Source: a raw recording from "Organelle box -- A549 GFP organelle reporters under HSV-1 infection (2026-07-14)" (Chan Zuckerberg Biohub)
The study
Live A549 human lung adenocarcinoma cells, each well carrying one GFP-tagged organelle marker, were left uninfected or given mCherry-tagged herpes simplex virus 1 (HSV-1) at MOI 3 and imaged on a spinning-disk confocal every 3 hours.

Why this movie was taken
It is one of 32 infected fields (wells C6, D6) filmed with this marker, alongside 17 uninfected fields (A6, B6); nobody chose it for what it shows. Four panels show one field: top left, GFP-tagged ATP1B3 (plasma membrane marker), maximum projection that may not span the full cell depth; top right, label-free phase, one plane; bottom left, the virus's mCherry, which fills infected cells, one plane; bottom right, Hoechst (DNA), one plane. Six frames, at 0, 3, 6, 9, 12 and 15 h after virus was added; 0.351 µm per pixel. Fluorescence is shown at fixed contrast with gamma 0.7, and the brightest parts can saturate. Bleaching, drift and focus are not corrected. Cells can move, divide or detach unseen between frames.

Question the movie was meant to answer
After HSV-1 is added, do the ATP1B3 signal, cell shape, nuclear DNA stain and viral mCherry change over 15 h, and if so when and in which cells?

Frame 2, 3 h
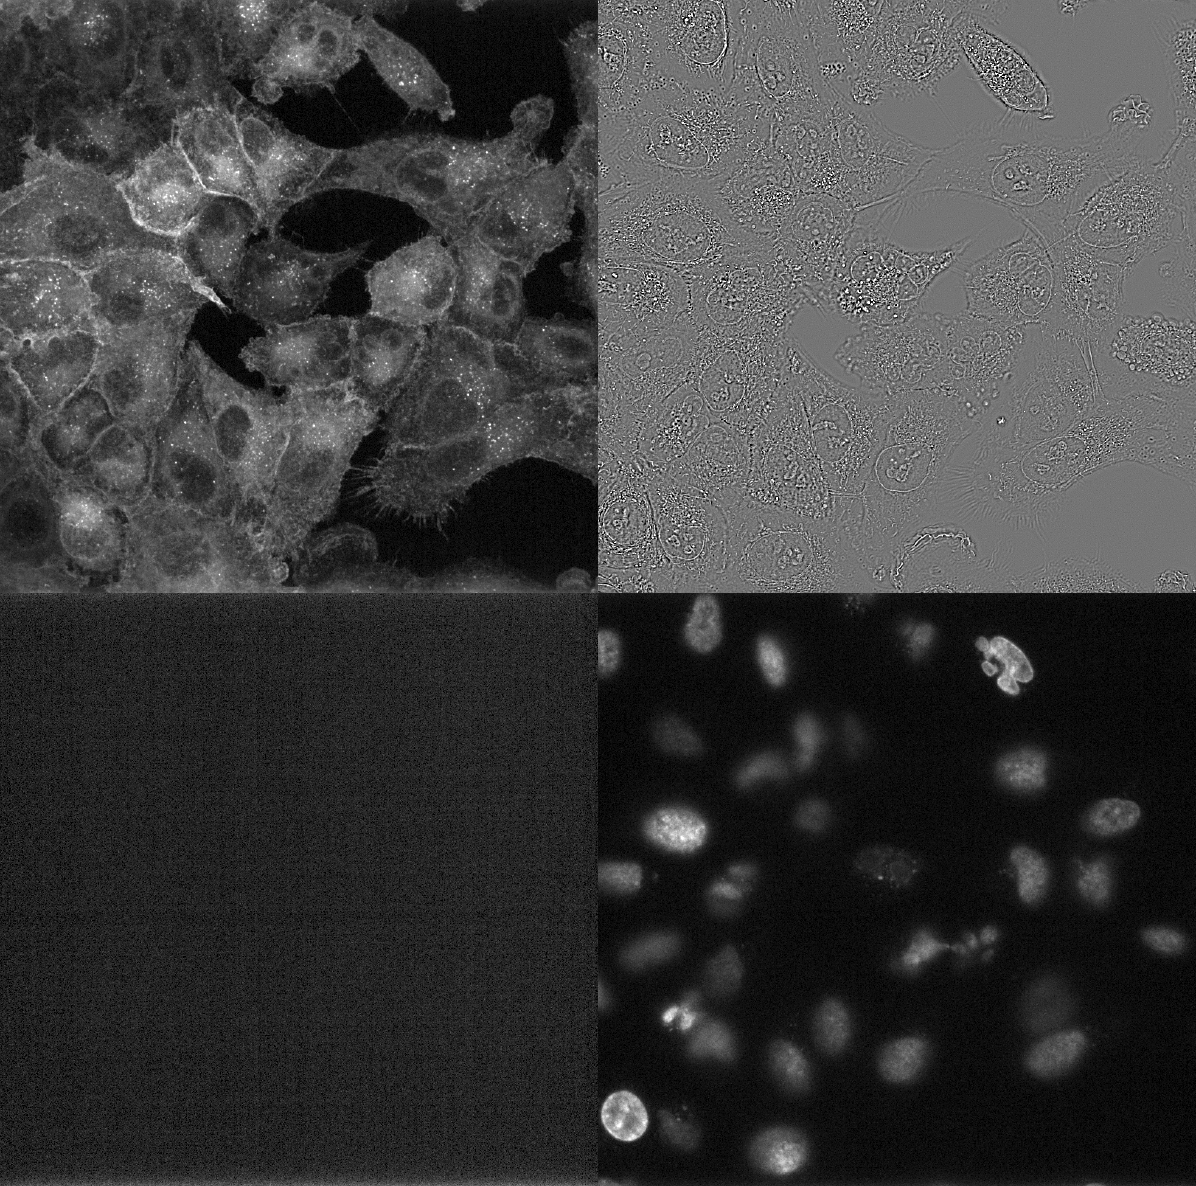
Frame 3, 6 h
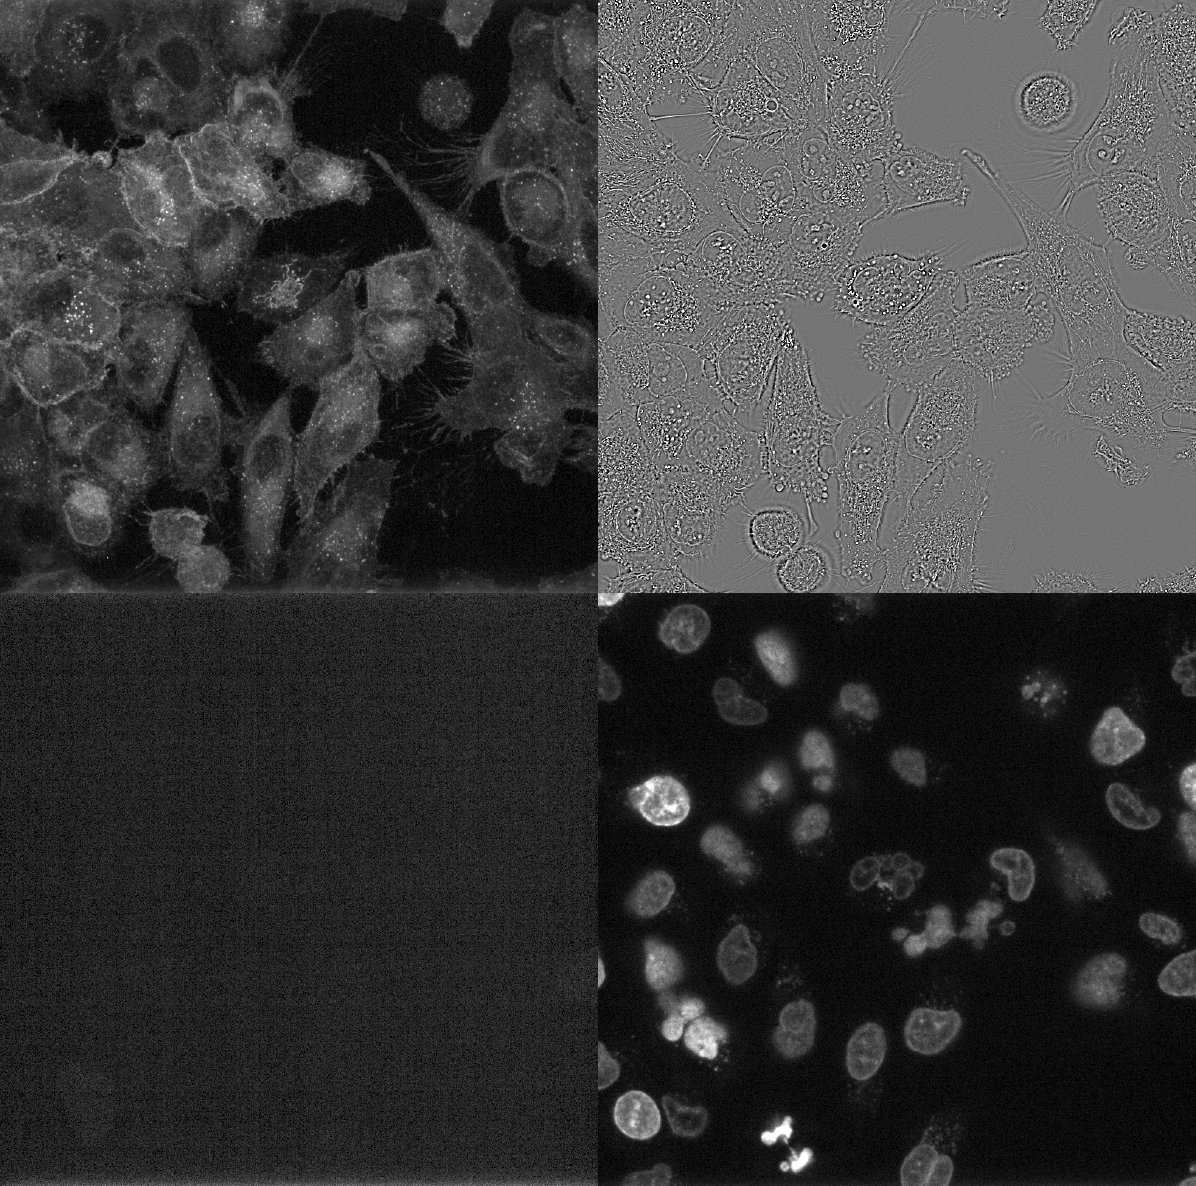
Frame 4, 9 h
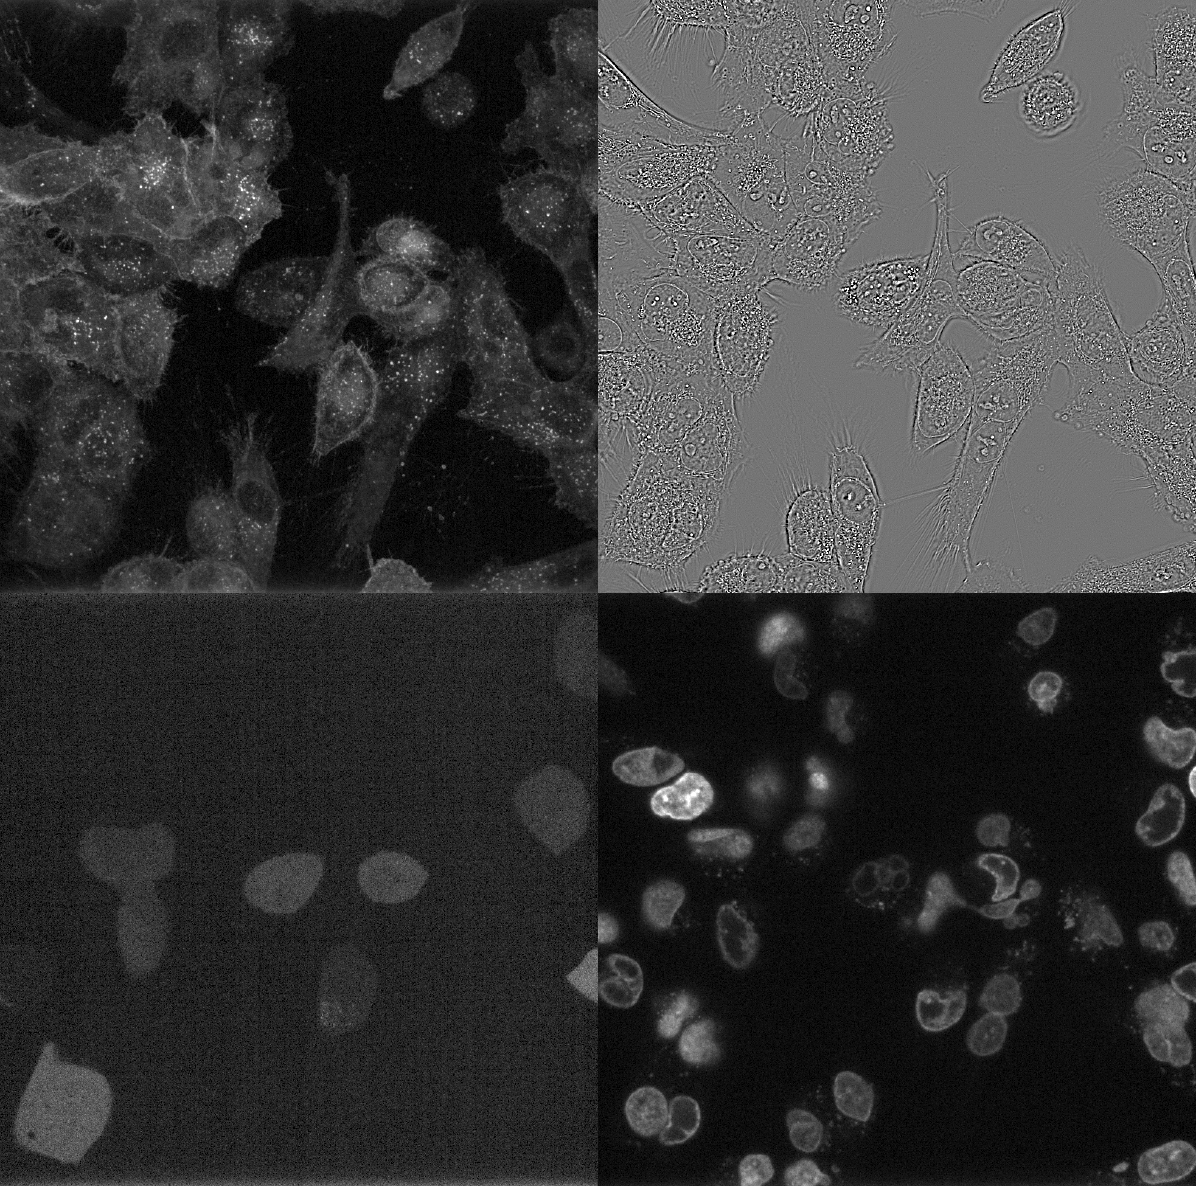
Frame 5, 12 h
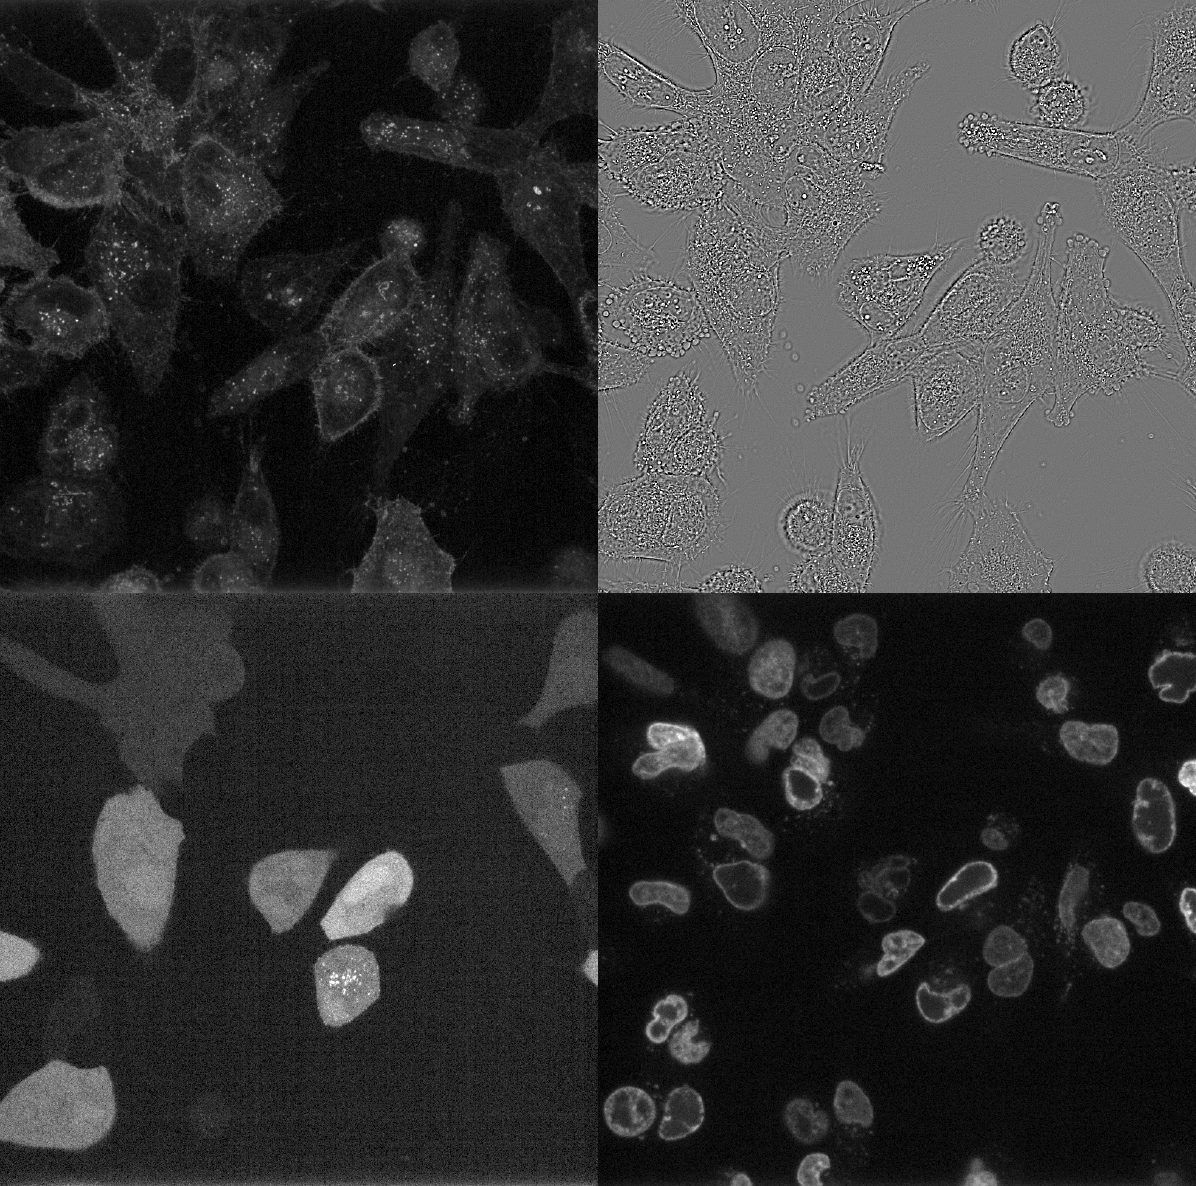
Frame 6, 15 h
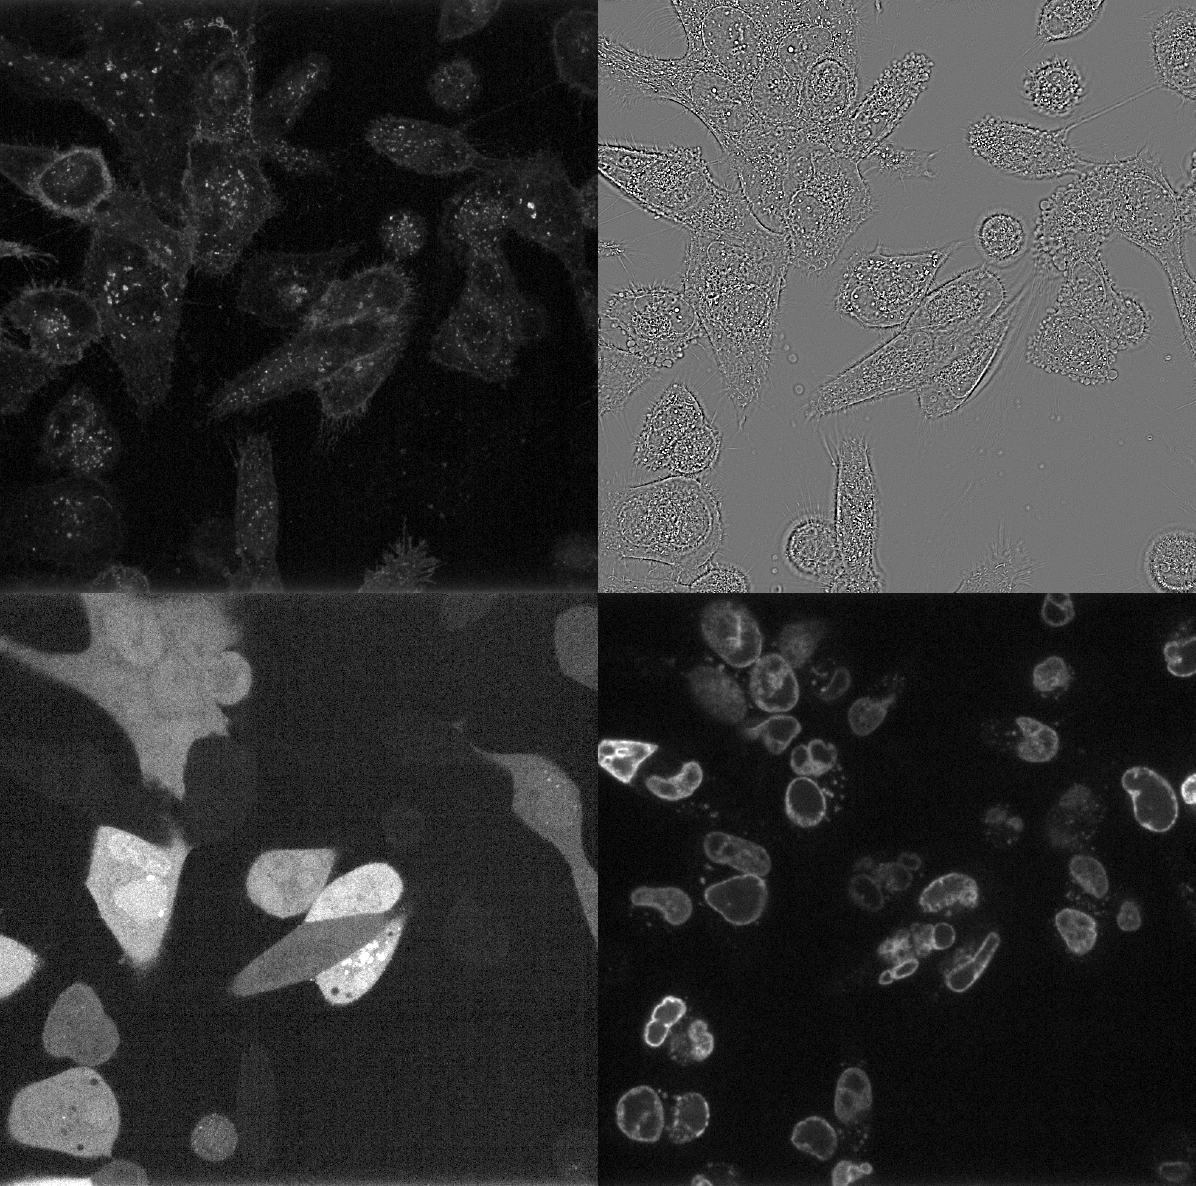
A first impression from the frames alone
Surface ATP1B3 signal falls as much in mCherry-dark cells as in positive ones. Seen: mean ATP1B3 signal falls to about 60, 45, 26 and 20% of its start at 6, 9, 12 and 15 h, against 66-88% in uninfected fields, and dark cells are no better preserved than positive ones. Known: HSV-1 suppresses host protein synthesis. Inference: either most dark cells are already infected below detection, or the culture as a whole loses the Na+/K+-ATPase subunit through retraction, secreted signals or the inoculum. Loss of the tag's fluorescence or its promoter activity is not the same as loss of pump function.

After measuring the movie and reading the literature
Membrane-pump marker fades before viral red appears
After herpes virus is added, a GFP-tagged sodium-pump subunit fades to about a quarter of its starting level, as much in cells without the virus's red marker as in cells with it; some of those dark cells were seen to turn red later, but whether all were infected was not tested.

First, what is missing: no stain independent of mCherry shows which dark cells are infected, and no inactivated or vhs-null virus tests the cause. The result below is a measured pattern with an inferred explanation.

ATP1B3, a sodium-pump beta subunit, marks the plasma membrane in these A549 cells. After mCherry-tagged HSV-1 is added, its GFP in this field falls to 61, 43, 27 and 20% at 6, 9, 12 and 15 h. Cells retract, but brightness per covered pixel still falls to 25%; two uninfected fields settle at roughly 75-87%.

Dark and positive cells fade alike. Around each nucleus in four infected fields, GFP was 0.63 and 0.54 at 6 h, 0.47 and 0.45 at 9 h, 0.31 and 0.33 at 12 h, 0.22 and 0.25 at 15 h, against about 0.8 to 0.86 uninfected. At 12 h, 0 of 60 dark nuclei exceeded the uninfected median; at 9 h, 10 of 87 still did. In one field at 9 h dark cells were brighter than positive ones.

Many dark cells are probably infected already. Positive nuclei rose from 14 of 141 at 6 h to 119 of 148 at 15 h. Dark nuclei linked to a later positive were already dim: 30 of 36 at 6 h, 19 of 22 at 9 h and 20 of 20 at 12 h lay below the uninfected median. Dark nuclei as a group also show a raised DNA rim, resembling known HSV-1 chromatin margination (abstracts).

Several results go against making this general. Of 87 dark nuclei at 9 h, 54 could not be followed; 11 stayed dark to 15 h and were the dimmest. Only 26 of 87 had a rim above the uninfected 90th percentile, and none of this excess was seen in the main field's median at 6 h. Rim strength does not predict GFP, and low-rim dark nuclei are dim too. Early infection, abortive infection and a culture-wide effect all remain possible. HSV-1-exposed cells lacking an ICP4 reporter are known to carry viral transcripts.

Projection may alter the size of the fall and cannot separate surface from internal GFP; unreplaced bleaching may steepen it. Neither obviously explains parity within one frame. There are two wells per condition.

The closest paper I opened reports bulk loss of plasma-membrane proteins in HSV-1-infected epithelial cells, and host RNA shutoff from 2 h is known. What is left is the per-cell time course for one tagged subunit. It is a new example of a known kind, and a caution against using mCherry-dark cells as uninfected controls.

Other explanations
1. Abortive infection or a culture-wide effect (signals, inoculum, medium) in dark cells: about 25%. For: 11 of 11 nuclei followed dark from 9 to 15 h were dim; dark cells without a rim are dim; GFP does not clearly depend on distance to the nearest positive nucleus (rho 0.03, p 0.78 at 9 h; 0.24, p 0.07 at 12 h); infected fields are already slightly lower at 3 h (0.82 vs 0.92, p 0.0011) when no nucleus is positive, which very early shutoff would also give. Against: nominal MOI 3 predicts about 5% uninfected (Poisson, inference); dark nuclei as a group have raised rims. Whether controls were mock-treated is not stated.
2. Retraction or cell loss only: rejected as sole cause.
3. Bleaching: about 5% alone. Uninfected fields lose about 20% by 9 h, then plateau. Bleaching that is not replaced when synthesis stops could add to the fall; not separable.
4. Display, projection or averaging. Gamma was inverted and saturation was under 0.3% of pixels. The projection may miss part of the cell depth and mixes surface with internal GFP, so it could change the size of the fall or hide redistribution; since cells round up, lost depth could contribute. It does not obviously explain equal loss in dark and positive cells of one frame. Field averaging is excluded by the per-nucleus test.
5. mCherry missed because it is one plane: minor; ring test unchanged. Relative heights of the single planes are not stated.
6. Dying cells among never-positive nuclei: possible for the dimmest; removing small or irregular nuclei leaves the medians.
7. Loss of tag fluorescence or reporter expression rather than native protein: not testable.

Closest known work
Nearest: PMC7273502 (opened, passages): HSV-1 in ARPE-19 epithelial cells; the most pronounced impact included plasma-membrane proteins, all downregulated. Same: broad membrane-protein loss. Differs: bulk mass spectrometry; the passages returned do not name ATP1B3. Left as new: the per-cell live time course of ATP1B3-GFP and its parity in reporter-dark cells.
PMC6570482 (opened, passages): 45% of HSV-1-exposed fibroblasts were ICP4-negative, though nearly all cells had some viral transcripts. Same: reporter-negative is not uninfected. Differs: transcripts at 5 h, no ATP1B3 protein.
PMC7539533 (opened, passages): HSV-1 time-course proteomics and surface profiling; 496 human proteins down more than 2-fold, plus pUL56 removal of surface proteins. Differs: bulk; ATP1B did not appear in the passages and its tables were not available, so it may contain ATP1B3.
PMC7925104 (opened, passages): tegument vhs cleaves host mRNA by 2 h, host transcription declines from 3-4 h. Differs: RNA, fibroblasts.
PMC3838292 (opened, passages): vhs-dependent loss of membrane protein tetherin. Differs: another protein, fixed cells and protein levels.
PMC13644772 (opened, passages): pUL56 and neuronal ion channels; passages did not show ATP1B3.
PMC6832731 (not opened, abstract): gradual chromatin margination.
PMC8283768 (not opened, abstract): Na,K-ATPase beta-subunit degradation in alveolar cells under high CO2; not viral.

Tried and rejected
Cell-area loss as the sole cause. Nuclear quality, mCherry threshold and ring filters: no change. Pixel test independent of nuclei. Hoechst rim as predictor of GFP in dark nuclei: none at 6-15 h, weak at 3 h (rho -0.19, p 0.025). Distance to nearest positive: no clear relation. Linking against shifted fields: 61% vs 18-22%. Strict linking by later fate: same result, fewer nuclei; at 3 h later-positive nuclei did not differ from uninfected (0.84, n=30, p 0.16). Rejected claims: that most dark cells are shown to be infected, and that the fall affects almost every cell at all times. Two scripts stopped on rounding errors and were rerun.

